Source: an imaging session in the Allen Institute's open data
# Strong gratings quiet most interneurons in visual cortex, while two small groups favour slow or fast motion

In the primary visual cortex of this mouse, most inhibitory neurons were busiest when there was little or nothing to see. A plain grey screen kept them active. A fast, high-contrast moving pattern turned seven in ten of them down, and the effect of a strong pattern outlasted it by several seconds.

Two minorities did the opposite. Forty-six cells were most active for the slowest motion shown, and 23 for the fastest. The second group lay almost entirely more than 200 µm below the surface. On average, its cells began by responding almost equally to every speed. Their preference emerged after about a third of a second, apparently because the response faded for slow motion and held for fast.

## The circuit and the experiment

Cortical interneurons release GABA and fall into a few families. Parvalbumin (PV) cells inhibit the cell bodies of excitatory neurons, and somatostatin (SST) cells inhibit their dendrites. VIP cells mainly inhibit SST cells, which inhibit them in return. Lamp5 cells dominate layer 1, just under the surface. Earlier work found that strong gratings drive SST cells and suppress VIP cells, whereas faint gratings favour VIP cells (Millman et al., 2020, eLife).

Here the calcium indicator jGCaMP8s was expressed in all these families at once, in a five-month-old female mouse. Two-photon imaging followed 504 cell bodies at eight depths from 32 to 344 µm, roughly layer 1 to upper layer 4, about 11 times a second. The family of each cell is unknown, so every family name attached to a cell below is a guess.

The mouse had no task. It watched 1,091 drifting gratings, each lasting 2 s and followed by 1 s of grey, moving in eight directions. One kind of block varied contrast from 5 to 80% at a drift rate of 1 Hz (one stripe cycle per second). The other varied drift rate from 1 to 15 Hz at 80% contrast. Each kind ran twice, with six minutes of grey in the middle. On 29 trials the grating was omitted, which shows what the cells do when left alone. The mouse ran 64% of the time, typically at 44 cm/s, and rarely stopped for as long as 10 s.

The stimulus log was 20 s early and was realigned using the responses, so latencies are good to about 0.1 s. Gratings were logged only by number. Their contrast, rate and direction were inferred from the protocol and the order apparent in the responses. Activity is given as ΔF/F, the percentage by which fluorescence exceeds a cell's low baseline, and differences as percentage points. Zero need not mean silence.

## Strong gratings suppress seven cells in ten

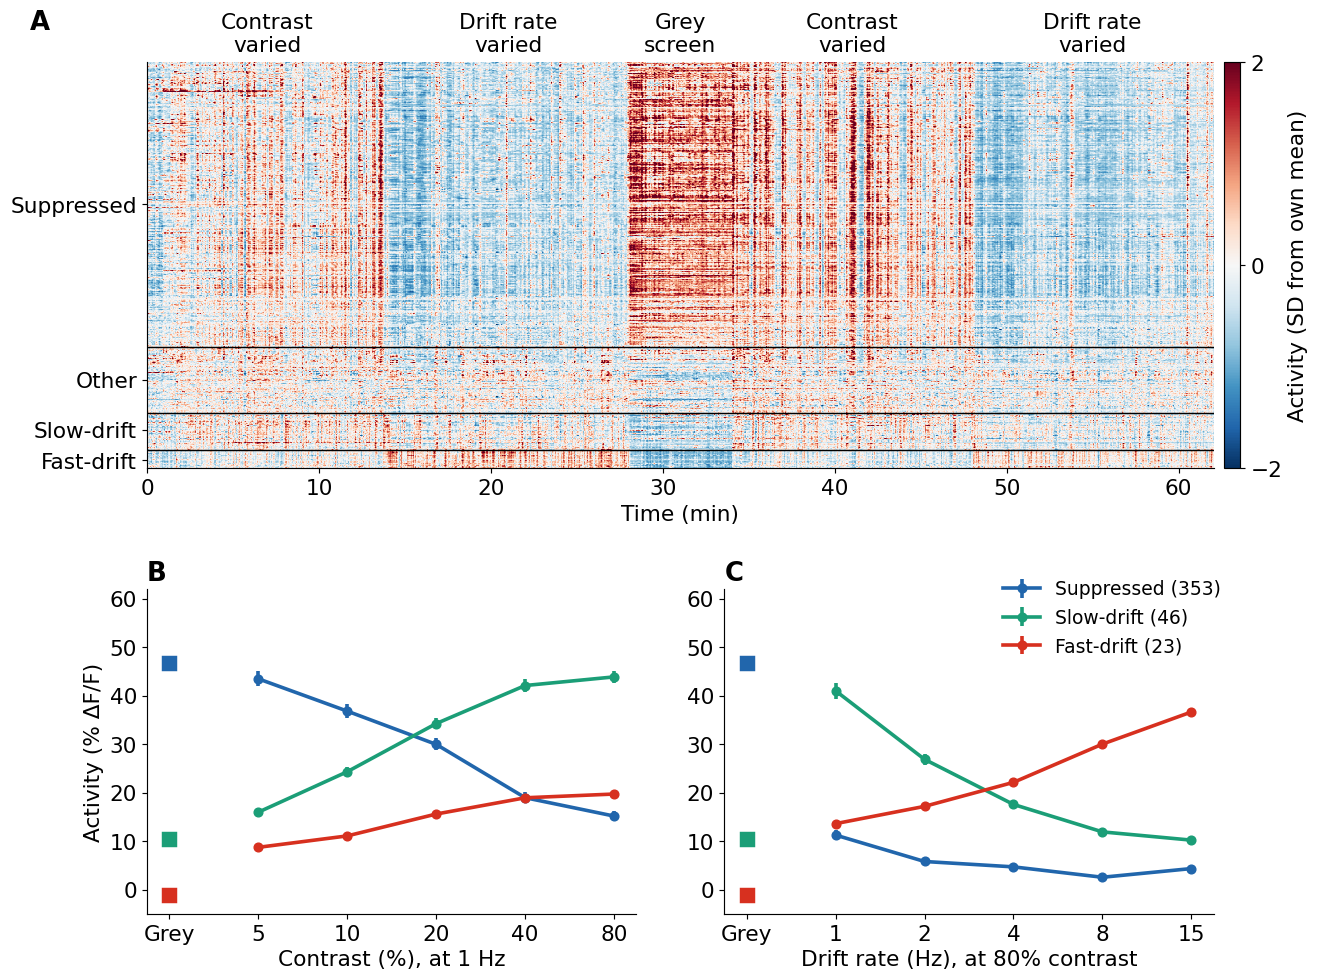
The top panel shows every cell across the hour, and the grey period stands out as a block of high activity. In all, 353 cells (70%) were significantly less active during 8–15 Hz gratings than on omitted trials, and were not excited by slow gratings either. These suppressed cells averaged 47% ΔF/F on the long grey screen. They fell to 30% at 20% contrast, to 15% at 80% contrast, and to 3% when the high-contrast grating drifted at 8–15 Hz. They made up 81% of the cells down to 179 µm and 50% of those in the two deepest planes.

The suppression belongs to the cell bodies. It remained significant in 338 of them after the entire glow of the surrounding fibres was subtracted. Of 345 cells picked as suppressed in the first half of the session, 343 were again below their omitted-trial level in the second. Contrast also suppressed the group when the mouse stood still. Removing 16 cells that might have been seen twice in neighbouring planes left the share at 69%.

Two minorities were excited instead. Forty-six slow-drift cells (9%), scattered over all depths, grew more active with contrast and less active with speed, from 41% ΔF/F at 1 Hz to 10% at 15 Hz. The 23 fast-drift cells (5%) went from about zero on grey to 14% at 1 Hz and 37% at 15 Hz. The other 82 cells fitted none of these descriptions. The groups are divisions of a graded population, and need not be cell types.

So much suppression is unexpected. In molecularly identified interneurons viewing briefer gratings, only one family, called Sncg, was uniformly suppressed. VIP and Lamp5 cells were mixed, and responsive PV and SST cells were almost always excited (Bugeon et al., 2022, Nature). Sncg, VIP and Lamp5 cells could supply much of the suppressed group near the surface, but probably not half of the deepest cells. A plausible explanation is that a strong, sustained grating lowers activity in the whole local network. In mouse visual cortex, extra drive to inhibitory cells can paradoxically reduce their firing, because they lose the excitation that sustained them (Sanzeni et al., 2020, eLife). Excitatory cells were not recorded here, so that step is untested.

## Fast-drift cells start alike for every speed, then keep going for fast motion

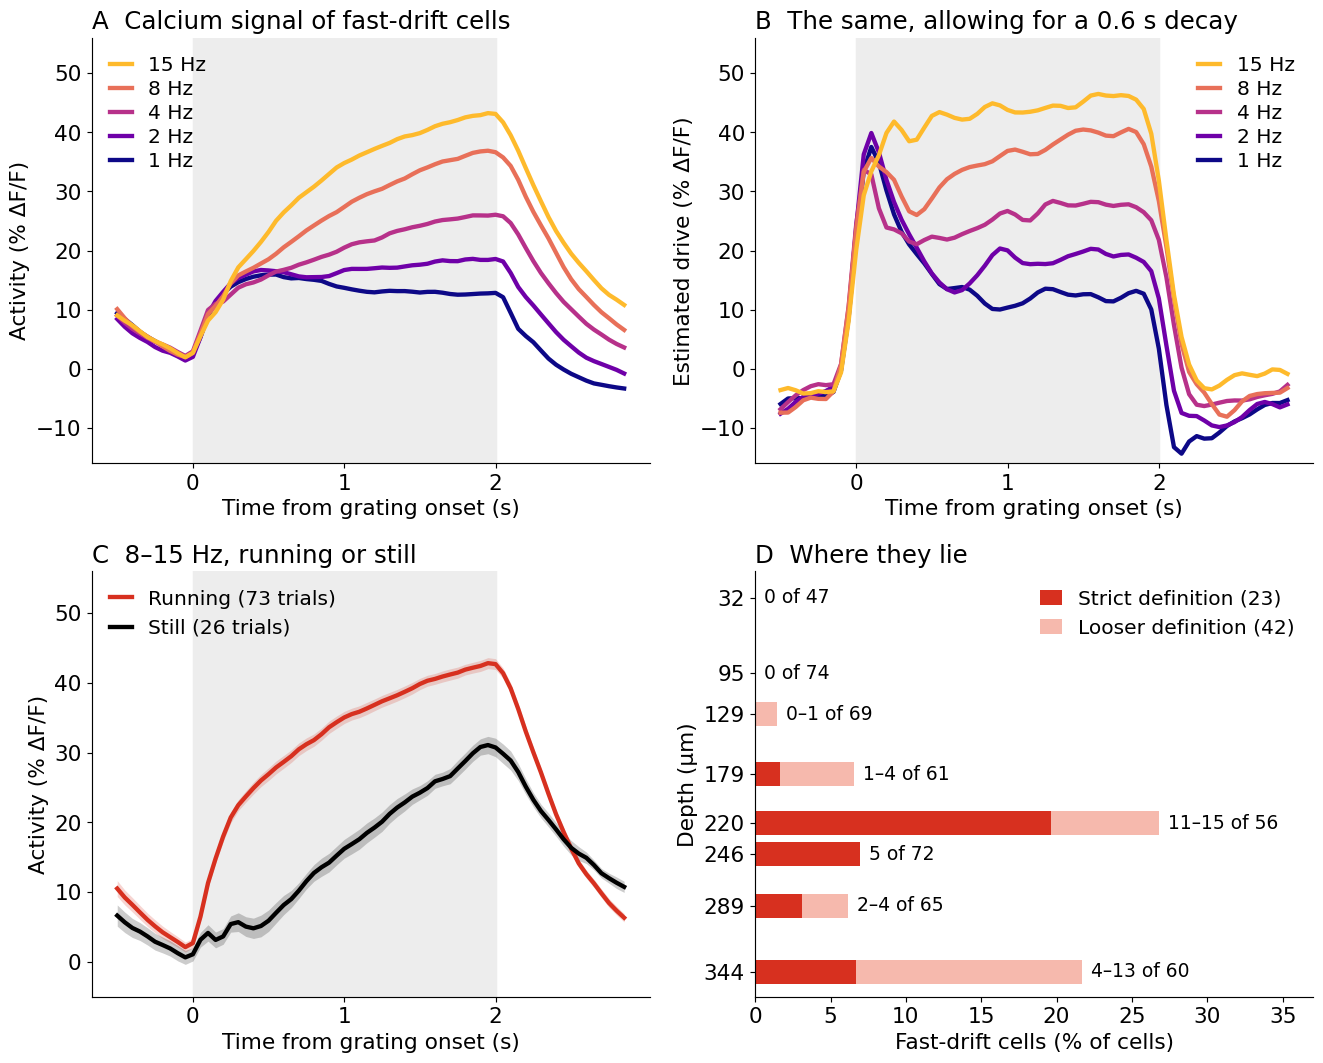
Between 0.2 and 0.4 s after onset, the fast-drift cells averaged 14% ΔF/F for a 1 Hz grating and 16% for a 15 Hz grating. The two responses separated at about 0.4 s. By the end of the grating they stood at 13% and 43%, with the intermediate rates in order between them. The signal climbed at 15 Hz in all 23 cells. The group's uncorrected fluorescence climbed too, while the surrounding fibres dimmed. Cells chosen from the first half of the session showed the same pattern in the second.

A climbing calcium signal need not mean rising firing. After a 15 Hz grating the signal halved in about 0.4 s, a decay time constant of 0.6 s. Steady firing seen through that decay would need about 1.4 s to reach 90% of its peak, which is just what the cells took. Panel B allows for the decay. Every speed then evokes a similar opening burst, which falls by about two-thirds within a second at 1 Hz but holds nearly level at 15 Hz. Only four cells still climb steeply. The signal decayed twice as quickly after 1 Hz gratings, however, so some real growth in the others remains possible.

Fast-drift cells were all but absent from the upper planes. Only one of the 251 cells down to 179 µm qualified, against 22 of the 253 below. Sixteen lay at 220 and 246 µm, probably lower layer 2/3, and the 220 µm plane alone held 11. No two were within 24 µm of each other sideways, so none was counted twice. They may be just as common deeper down. A looser definition, which trusts the correction for surrounding fibres, admits 42 cells, with nearly as many at 344 µm (13) as at 220 µm (15).

One guess is that any grating's arrival excites these cells, and that only fast drift keeps renewing the input. SST cells are candidates, because their excitatory synapses strengthen with repeated use (Stachniak et al., 2023, Journal of Neuroscience). But that property delays recruitment, and the prompt opening burst would suit PV cells at least as well. Nor does a climbing response identify a family: over longer stimuli, others found growth to be commoner in PV and VIP cells than in SST cells (Heintz et al., 2022, Nature Communications).

## The response to fast motion is prompt only during running

Panel C above splits the fast-drift response by behaviour. When the mouse ran steadily through an 8–15 Hz grating (73 trials), the cells jumped 19 points within the first 0.4 s. When it stood nearly still (26 trials), they rose only 3, and most of the response began half a second late. The later rise in the signal was similar in the two states, 20 points during running and 24 during stillness. The response therefore does not come from the mouse speeding up at the sight of fast motion.

Slow-drift cells also lost most of their early step when the mouse was still. Their sustained response to a strong 1 Hz grating was about twice as high during running, 49% against 25%. Running lifted the suppressed cells at 5% contrast, from 32% to 47%, but could barely lift them against fast gratings, from 1% to 4%. On the grey screen, 38% of all cells rose significantly with running speed and 17% fell.

Running is known to raise visual responses in several interneuron families (Bugeon et al., 2022). Here their timing differed too. Allowing for the calcium decay, fast-drift cells were fully driven from the start during running, and built up gradually only during stillness. Running may bring them close enough to threshold to follow the first volley of visual input. Stillness in this mouse meant brief pauses, typically 1.8 s, so true rest was never sampled.

## The excited cells do not visibly push the others down

The averages invite a simple story in which fast-drift cells inhibit the suppressed majority. If that link dominated, a trial with an unusually large fast-drift response should bring unusually deep suppression. It did not. Across 221 fast-grating trials, with the effects of stimulus and running removed, the two groups fluctuated in the same direction (correlation +0.30). On the grey screen they did so more strongly (+0.55). Much of this may be shared background: subtracting the entire glow of the surrounding fibres brought the first figure to about zero, though not below it.

Cells were more closely tied within each of the two groups. On those same trials, pairs of fast-drift cells correlated at 0.34 on average and pairs of suppressed cells at 0.26, against 0.09 for mixed pairs. Each group probably shares an input. A common drive, such as arousal, could be hiding real inhibition between the groups. The recording nevertheless gives no direct support to the idea that these few cells silence the rest.

## Suppression lingers, most of all in the upper layers

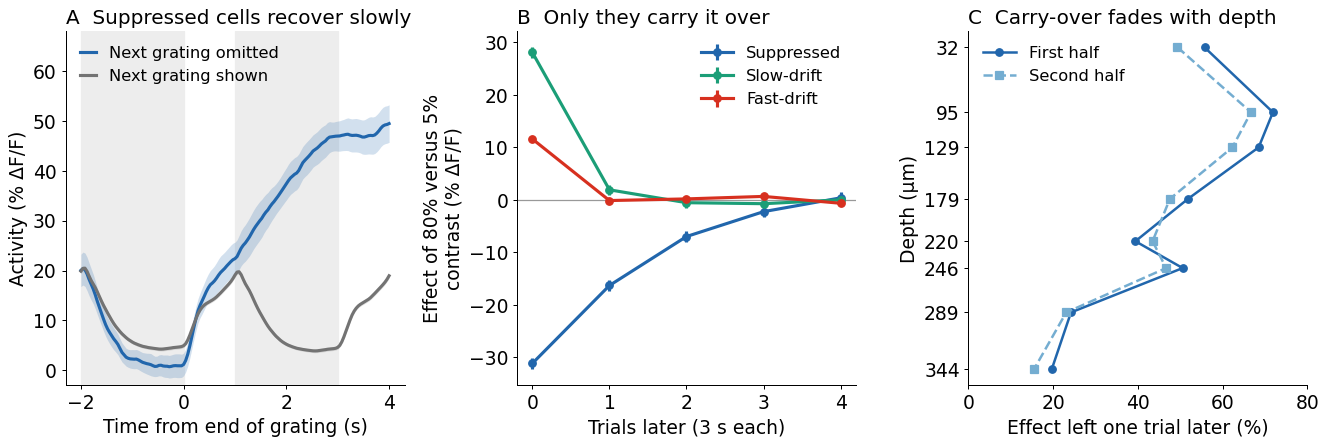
The suppressed cells went down quickly and came back slowly. On the 14 occasions when a grating was omitted in the drift-rate blocks, they took 1.1 s to recover halfway and 2.4 s to recover 90%. With only 1 s between gratings, they usually met each new stimulus still under the influence of the last.

Raising contrast from 5 to 80% lowered their activity by 31 points on the trial itself. It lowered activity by 16 points on the next trial, 3 s later, and by 7 points on the trial after that, allowing for running and for the gratings in between. Neither excited group kept such a record on average: at most 7% of their contrast effect survived to the next trial.

The carry-over depended on depth. In suppressed cells at 95 and 129 µm, 70% and 67% of the effect remained one trial later. In layer 1 the figure was 54%. At 289 and 344 µm it was only 26% and 19%. The two halves of the session gave nearly the same profile. Brighter cells and cells with slower signals carried over somewhat more, but the depth trend survived allowing for both. At every depth the signal could fall by half in under 0.5 s, far quicker than the carry-over.

Deeper suppression did not mean slower recovery. A 15 Hz grating pushed the cells lower than a 1 Hz grating did, to about 4% against 9%. One second later the order had reversed, to 23% against 14%. The aftereffect thus seems to be a separate process from the suppression. One guess is that slow, strong gratings adapt the excitatory cells that feed these interneurons. Another is a slow inhibitory current, such as that from GABA-B receptors. Either way, superficial interneurons here reflect the contrast of roughly the last six seconds.

The cells also kept a trace of orientation. In the drift-rate blocks, where every grating was strong, one that repeated the previous orientation suppressed them less, leaving 10% ΔF/F against 4% after a change. The gap appeared at every depth and in both halves of the session, though not detectably in the contrast blocks. Fast-drift cells were also about 5 points more active on repeats. Whatever holds the suppressed cells down may therefore be driven by orientation-tuned neurons that adapt.

## In suppressed cells, the rise to faint gratings is mostly recovery

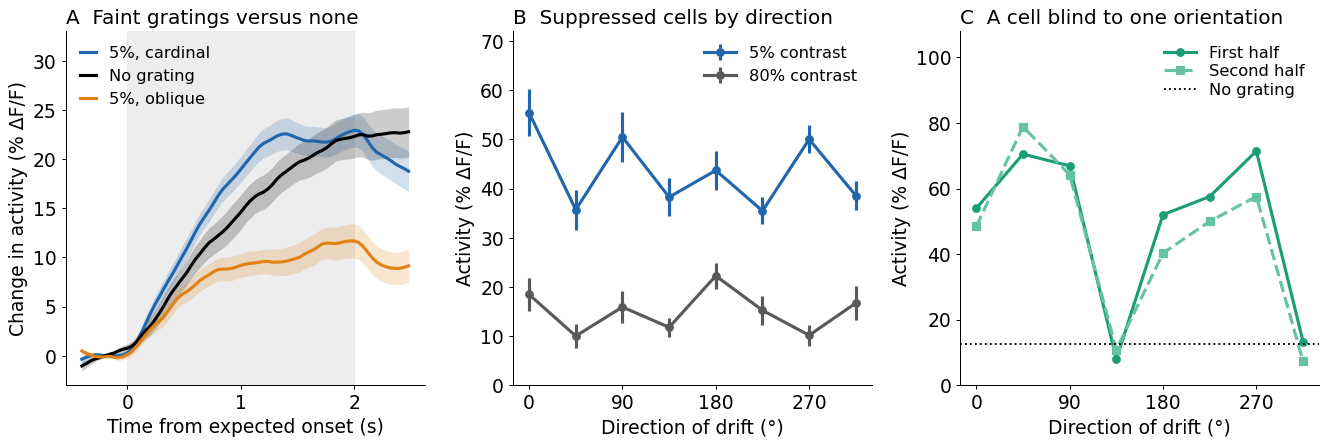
Compared with the moment before onset, 89% of all cells became significantly more active during a 5% grating. That looks like remarkable sensitivity. But the suppressed cells rose by 15 points during these gratings and by 17 points when no grating came at all. With starting level and running taken into account, the faint grating added 0 ± 2 points (± standard error). On average, these cells were simply recovering from earlier stimuli. The slow-drift and fast-drift cells really did respond, by about 10 and 9 points, and between a third and two-fifths of all cells rose more than on omitted trials.

The suppressed cells' zero hides a real signal. Faint gratings drifting along the cardinal axes, horizontally or vertically, added 5 ± 2 points, and oblique ones subtracted 5 ± 2. The group averaged 50% ΔF/F for cardinal and 37% for oblique directions, and 98% of its cells leaned the same way. The gap appeared at every depth and in both halves of the session, and the mouse ran at similar speeds for both kinds. At 80% contrast it shrank to 4 points.

At 5–10% contrast, about nine in ten suppressed cells had a cardinal direction as their favourite. Millman and colleagues reported that VIP cells prefer front-to-back motion at low contrast, but here the commonest favourite changed between the two halves of the session, and only the four-lobed pattern held. A bias shared by so many cells probably arrives through a common input, perhaps from the retina or thalamus. The way the screen renders very faint oblique stripes cannot be ruled out as a cause.

## Stable preferences, almost no indifferent cells and a few oddities

Almost no cell ignored the screen. Activity depended on which grating was shown in 503 of the 504, and in 486 after discounting everything shared with nearby fibres or with running. Cells too dim to be outlined would have been missed, so this is not a census of all interneurons.

Preferences held across the 34 minutes separating repeats of a block. For the median cell, the two halves correlated at 0.97 for contrast tuning and 0.90 for drift-rate tuning. Direction tuning for strong slow gratings was just as repeatable in the two excited groups, at about 0.9, but less so in the suppressed cells, at 0.5–0.6. Response size was less constant: slow-drift cells fell from 48% to 36% ΔF/F, through habituation or a change in the optical signal.

A few cells stood apart. One at 289 µm, in the right panel above, gave 46–76% ΔF/F for six directions and nothing beyond its resting level for the remaining opposed pair. Another in the same plane had a similar gap at the perpendicular orientation. Broad excitation combined with narrowly tuned inhibition could carve such notches.

One layer 1 cell favoured faint patterns. It averaged about 5% on the long grey screen, 52% at 5% contrast and 6% at 80%. It also reached 26% on omitted trials, so about half of that response may be a rebound from earlier gratings. A very bright cell at 344 µm followed the previous grating's contrast more strongly than the present one's. It may integrate over seconds, or simply hold too much indicator. These are single cells, picked because they were extreme.

## What this adds up to

In this one restless mouse, a strong stimulus changed which interneurons were active. A large, mostly superficial population dominated on grey, gave way within about a second and returned over several seconds. Two small populations took over, one suited to slow motion and a deeper one suited to fast motion, and both answered more promptly when the mouse ran. Whether the fast-drift cells are a single molecular type, and whether excitatory cells fall along with the majority, are the two questions this recording most clearly leaves open.

